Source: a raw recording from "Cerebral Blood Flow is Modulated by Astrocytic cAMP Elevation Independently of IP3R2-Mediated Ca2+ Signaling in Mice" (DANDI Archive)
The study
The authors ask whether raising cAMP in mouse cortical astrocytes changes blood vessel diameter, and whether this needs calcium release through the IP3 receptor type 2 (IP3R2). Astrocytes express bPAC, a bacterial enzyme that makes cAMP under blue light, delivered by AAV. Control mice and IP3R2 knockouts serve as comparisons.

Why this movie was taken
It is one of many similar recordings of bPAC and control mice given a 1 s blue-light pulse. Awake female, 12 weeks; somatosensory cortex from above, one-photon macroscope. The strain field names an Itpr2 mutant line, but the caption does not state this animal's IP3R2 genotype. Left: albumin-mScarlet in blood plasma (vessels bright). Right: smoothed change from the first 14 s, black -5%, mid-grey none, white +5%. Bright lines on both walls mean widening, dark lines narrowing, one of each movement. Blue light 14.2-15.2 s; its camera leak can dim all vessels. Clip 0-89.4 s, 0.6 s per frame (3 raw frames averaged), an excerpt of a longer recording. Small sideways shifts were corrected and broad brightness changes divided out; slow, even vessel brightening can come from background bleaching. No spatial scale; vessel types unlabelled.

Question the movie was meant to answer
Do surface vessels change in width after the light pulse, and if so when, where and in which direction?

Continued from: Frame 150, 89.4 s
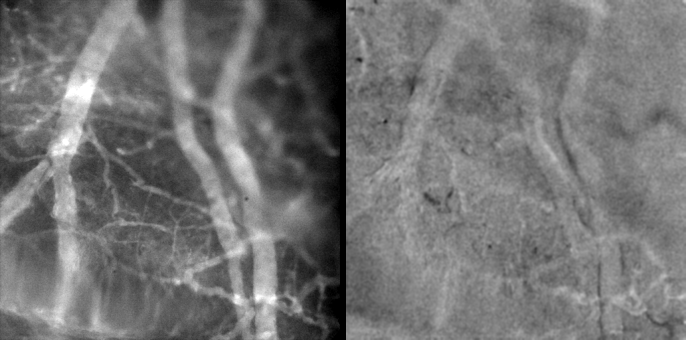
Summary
Surface vessels distribute and drain cortical blood. Arteriolar muscle sets calibre, while veins change mostly passively; vessel types here are inferred. The main activity began before the light. The lower right trunk widened about 5% at 10.2 s; at 11.4-12.0 s the link, the V-shaped branch with its entry, and the oblique vessel brightened together, and a fine branch beside the left trunk lost and regained plasma. The same network event repeated from 16.2 s, about 2 s after light onset, then every 3-4 s to the end. The oblique vessel rose at 11.4 s and stayed bright through the pulse, fading over about the next 20 s. The lower right trunk, slightly wide at 15.6-16.8 s, narrowed about 4-5% from 22.2 s, with lapses at 48.6-49.2, 65-74, 79.8-80.4 and 86.4-87.0 s, and was about 4% narrow at 89.4 s. The fine branch kept blocking and clearing, probably with blood cells.

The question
The movie answers the question partly. The only clear wall change after the pulse is slight narrowing of the lower right trunk from about 8 s after light onset, with interruptions. Its centre hardly moved, so displacement does not explain it, but it was also about 4% narrow at 0.0 s, and focus is not excluded. Higher up the darkening is mainly one-sided, so displacement contributes there. The left trunk moved without changing width. No vessel stayed clearly widened. The thin-branch pulses cannot be called a light response, because an equally organised one preceded the light. In one companion control recording vessels widened at about 16-20 s and then recovered, and blue light alone can dilate arterioles but not veins (PMC5290324), so an early dilation would need controls too. One animal with unstated expression, genotype and behaviour cannot link any change to astrocytic cAMP or IP3R2; repeated trials, controls and measured diameters are needed.

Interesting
The pulses usually show at the link's left-trunk end about 0.6 s before the V's entry, then in the V's lower arm about 0.6 s later; the oblique vessel does not lead, so its role as the feeder is weak. The added signal is slightly narrower than the vessel itself, which fits changing plasma content better than walls moving out, but dilation too small to resolve remains possible, and the entry's unbroken brightness at 22.2-26.4 s is hard to explain as a passing bolus. I am confident of the pulsing, not its cause. Two-photon line scans of diameter and red-cell flux would decide.

Several pulses (11.4, 49.8, 65.4, 81.6 and 88.2 s) follow a widening, or an easing of the narrowing, in the right trunk by about 1 s. Arousal or movement driving both is moderately likely, as arterioles in awake mice dilate soon after running starts (PMC7556878). Pupil and movement tracking would test it.

The plug-prone branch loses plasma at 49.8, 65.4, 76.2 and 81.6 s as a neighbouring route fills, and one spot in its loop darkens from 10.2 s and again from 73.8 s. Cell plugging with flow redirected at the junction is likely. Labelled red cells and leukocytes would test it.

